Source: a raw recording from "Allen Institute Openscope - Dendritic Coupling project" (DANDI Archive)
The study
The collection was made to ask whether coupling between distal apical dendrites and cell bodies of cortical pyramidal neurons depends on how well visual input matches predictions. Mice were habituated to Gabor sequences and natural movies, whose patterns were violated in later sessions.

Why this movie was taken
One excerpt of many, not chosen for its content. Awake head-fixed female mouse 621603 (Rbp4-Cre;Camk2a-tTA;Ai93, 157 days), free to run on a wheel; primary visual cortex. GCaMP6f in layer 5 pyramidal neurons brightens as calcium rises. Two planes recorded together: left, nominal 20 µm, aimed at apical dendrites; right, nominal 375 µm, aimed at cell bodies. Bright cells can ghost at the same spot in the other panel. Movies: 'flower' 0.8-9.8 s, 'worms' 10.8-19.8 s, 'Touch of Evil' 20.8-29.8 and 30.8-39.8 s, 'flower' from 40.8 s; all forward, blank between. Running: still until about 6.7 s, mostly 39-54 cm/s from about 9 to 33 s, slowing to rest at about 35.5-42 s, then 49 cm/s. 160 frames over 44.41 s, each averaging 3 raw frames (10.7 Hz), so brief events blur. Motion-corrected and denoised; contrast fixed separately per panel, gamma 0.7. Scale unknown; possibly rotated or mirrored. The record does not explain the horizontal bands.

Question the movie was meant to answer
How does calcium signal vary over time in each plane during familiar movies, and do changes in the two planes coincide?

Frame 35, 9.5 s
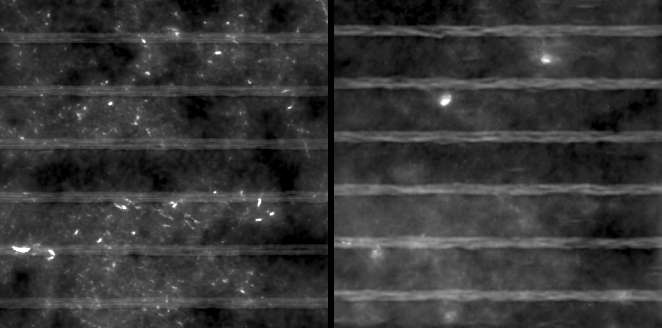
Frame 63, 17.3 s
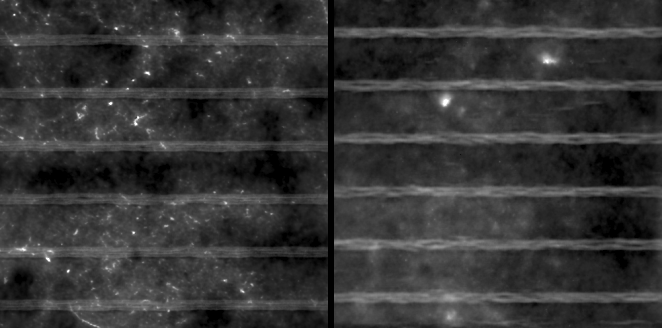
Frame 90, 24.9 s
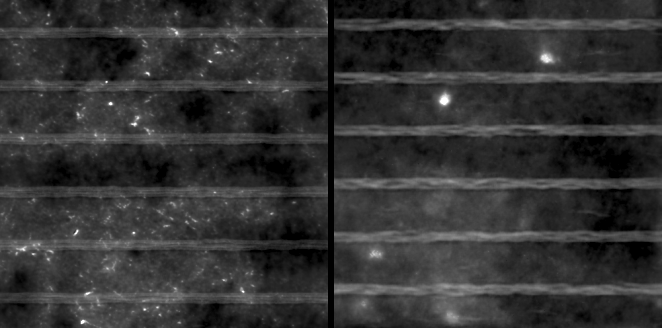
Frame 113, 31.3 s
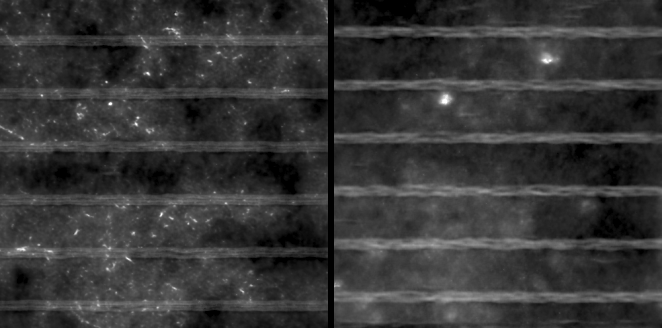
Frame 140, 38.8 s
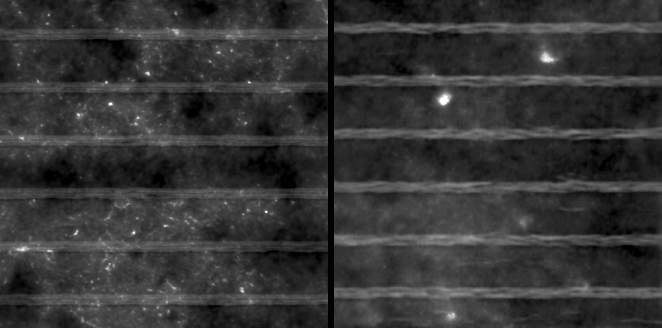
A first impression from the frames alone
One layer 5 soma peaks late in all four complete movies, about 7-9 s after onset, whatever the movie. This soma is brightest at about 8.1-8.7 s (7.3-7.9 s into 'flower'), 19.8-20.1 s (9.0-9.3 s into 'worms'), 29.0 s and 38.5-38.8 s (about 8 s into each 'Touch of Evil'). The notes treated the last two peaks as possible scene preference. Late peaks in two other movies suggest a signal tied to elapsed time or the approaching end of a familiar 9 s movie, or a slow intrinsic rhythm near the 10 s trial period. Three peaks come during running and one at rest, so locomotion alone does not explain them. Weaker raised signal at other times (around 22.6 s and 26-28 s), only four trials, and bands crossing the cell limit confidence.

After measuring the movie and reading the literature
One visual neuron brightens late in four clips
One cell in a mouse's visual cortex brightened near the end of four out of four 9-second film clips with three listed titles, but it was picked from about 22 active spots, so luck remains possible, and whether it follows elapsed time could not be tested.

First, what could not be tested: whether this cell follows elapsed time. It appears in one 44 s excerpt with four complete clips of equal length, and lies outside the field in both other recordings of this mouse.

What is seen is sound. A cell body at the lower edge of the deep plane brightens late in 4 of 4 clips, peaking 7.9, 8.8, 8.2 and 7.9 s after onset. The peaks remain in frames without a band, the soma stays put and the apical panel shows nothing there. Averaging three frames, denoising and clipped display can blur or flatten a peak, but would not place four of them some 10 s apart. Excerpting is the greater danger: four trials of one session were chosen, and this cell was noticed because it looked regular.

Against a time signal: the cell also peaks at 24.8 and 27.3 s in one 'Touch of Evil' and not comparably in the other. Within-cell surrogates give p=0.006, but among 22 active ROIs 0.11 such cells are expected by chance, so the field-wide p is about 0.1. The other four movies contain no convincing late cell and no excess of late-over-mid responses.

The comparison raised a wider question. In two other mice population activity repeats when a title repeats (r 0.20-0.34). In this mouse same-title repeats are absent in both natural-movie sessions, while four days later its deep plane repeats across titles (0.18 against -0.05 when shifted), with stripes at lags of 10, 20 and 30 s. There 13 of 64 ROIs share a peak time in all clips (0.65 expected), mostly at onset or offset; 3 of 64 peak at about 5 s. But only 4 of the 13 pass an amplitude criterion, two clip pairs there do not match, other mice also show weaker excesses (3 of 64, 4 of 57), and the main movie's cross-title r is only 0.03. Wrong titles for this mouse would explain part of it and cannot be checked here.

The nearest paper I opened, PMC13496207, finds ramps after brief stimuli in medial visual cortex and reads them as relaxation, not prediction. PMC7973048 finds delayed peaks in V1 without interval timing, and PMC10619982 about 10 preferred segments per V1 cell in one film. What would be new is a fixed late time across films in layer 5 of V1, and that rests on one cell.

I judge coincidence or separate late scenes likeliest (65%), elapsed time 15%, anticipation of the end under 2% (inference). The full session would decide: check the stimulus table, then align this cell to every trial by title and to long grey periods.

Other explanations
1. Elapsed time in the trial, whatever the title (about 15%). For; in the same mouse four days later 3 of 64 ROIs peak at 4.5-5.75 s in 4 of 4 clips of three titles, 13 of 64 share a time within 1.25 s (0.65 expected, shared-shift p=0.001; 10 of the 13 at onset or offset; only 4 pass an amplitude criterion, two of them mid-clip), and cross-title r is 0.18 against -0.05 shifted. Against: those are other cells at another time; one of them also fires 1 s into the fifth clip; clips 2-3 and 3-4 there hardly match (-0.06, 0.07); in the main movie cross-title r is only 0.03.
2. Wrong titles or trial order for this mouse, or stimuli not seen well (about 10%, would undo 1). For: same-title repeats are absent in both its movie sessions (apical -0.04 and -0.10; deep 0.02 and 0.07) but present in two other mice (0.20-0.34). Main clips 1 and 3 are most alike (0.27), and lag 20 s is the strongest in the deep plane. Against: no single relabelling fits; in the trial-pair peak count of a check the same-title pair T3-T4 is highest (6). A changing running state could also hide repeats.
3. Intrinsic rhythm near 10 s (about 8%). Intervals 10.9, 9.4 and 9.7 s; autocorrelation 0.4 at 9-10 s. Four cycles cannot separate this from 10 s trials. The Gabor movie of the same mouse has no 10 s repeat, but in other cells.
4. Anticipation of the end (under 2%): untestable with one duration; the second peak straddles offset.
5. Artefact (under 3%).
6. Running: peaks occur at run start, in running and at rest, so it is not sufficient; pupil and eye position are not available.

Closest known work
Nearest: PMC13496207 (opened in part): layer 2/3 excitatory, VIP and SST cells in medial visual cortex and PPC ramp between brief stimuli, also in naive mice; ramps reach a plateau by about 4 s and are read as relaxation, not prediction. Same: slow rise with time since onset in passive mice. Differs: area, layer, brief stimuli in place of continuous movies; this cell rises at about 6 s, then falls. 
PMC7973048 (opened in part): delayed transient peaks after familiar cues in mouse V1 without reward, with no interval timing. Differs: brief cue, spikes.
PMC10849505 (opened in part): time-specific activity in grey periods in V1 layer 2/3, largely unchanged by training.
PMC10619982 (opened in part): about 10 movie-fields per V1 cell; one film.
PMC8397750 (opened in part): V1 episodes at fixed times in a movie, with variable gain.
PMC6296521 (not opened): V1 with 1-7 s intervals.
Left as new, only if it held: one layer 5 cell with the same late time across different films.

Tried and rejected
- Crosstalk, bands and motion as causes.
- Apical segments that follow this soma: best r=0.72, inside the circular-shift null of 0.67-0.79, so no coupling is claimed.
- Population late rise: small and inconsistent between trials.
- Late-over-mid increase in all four trials: main 1 of 34, rec_15983678 1 of 64, rec_15985096 2 of 64, Gabor 0 of 79, rec_15984254 0 of 57, with 0.36, 1.24, 0.87, 0.73 and 0.15 expected: no excess.
- Locking at any one phase is not confined to this mouse: rec_15985096 3 of 64 (p=0.04), rec_15984254 4 of 57 (p=0.016), main 2 of 22 (p=0.046), Gabor 2 of 79 (p=0.22). The second main ROI, (252,204), peaks at trial edges and was not pursued.
- One apical cross-title pair in rec_15984254 also correlates (T3-W4 0.10, SE 0.02), so cross-title similarity is not unique to mouse 621603.
- ROIs (93,147) and (24,161) in rec_15983678 looked locked by peak time, but the traces show one dominant event and three onset-or-offset events.
- A last search on movement-locked activity was refused, limit reached.

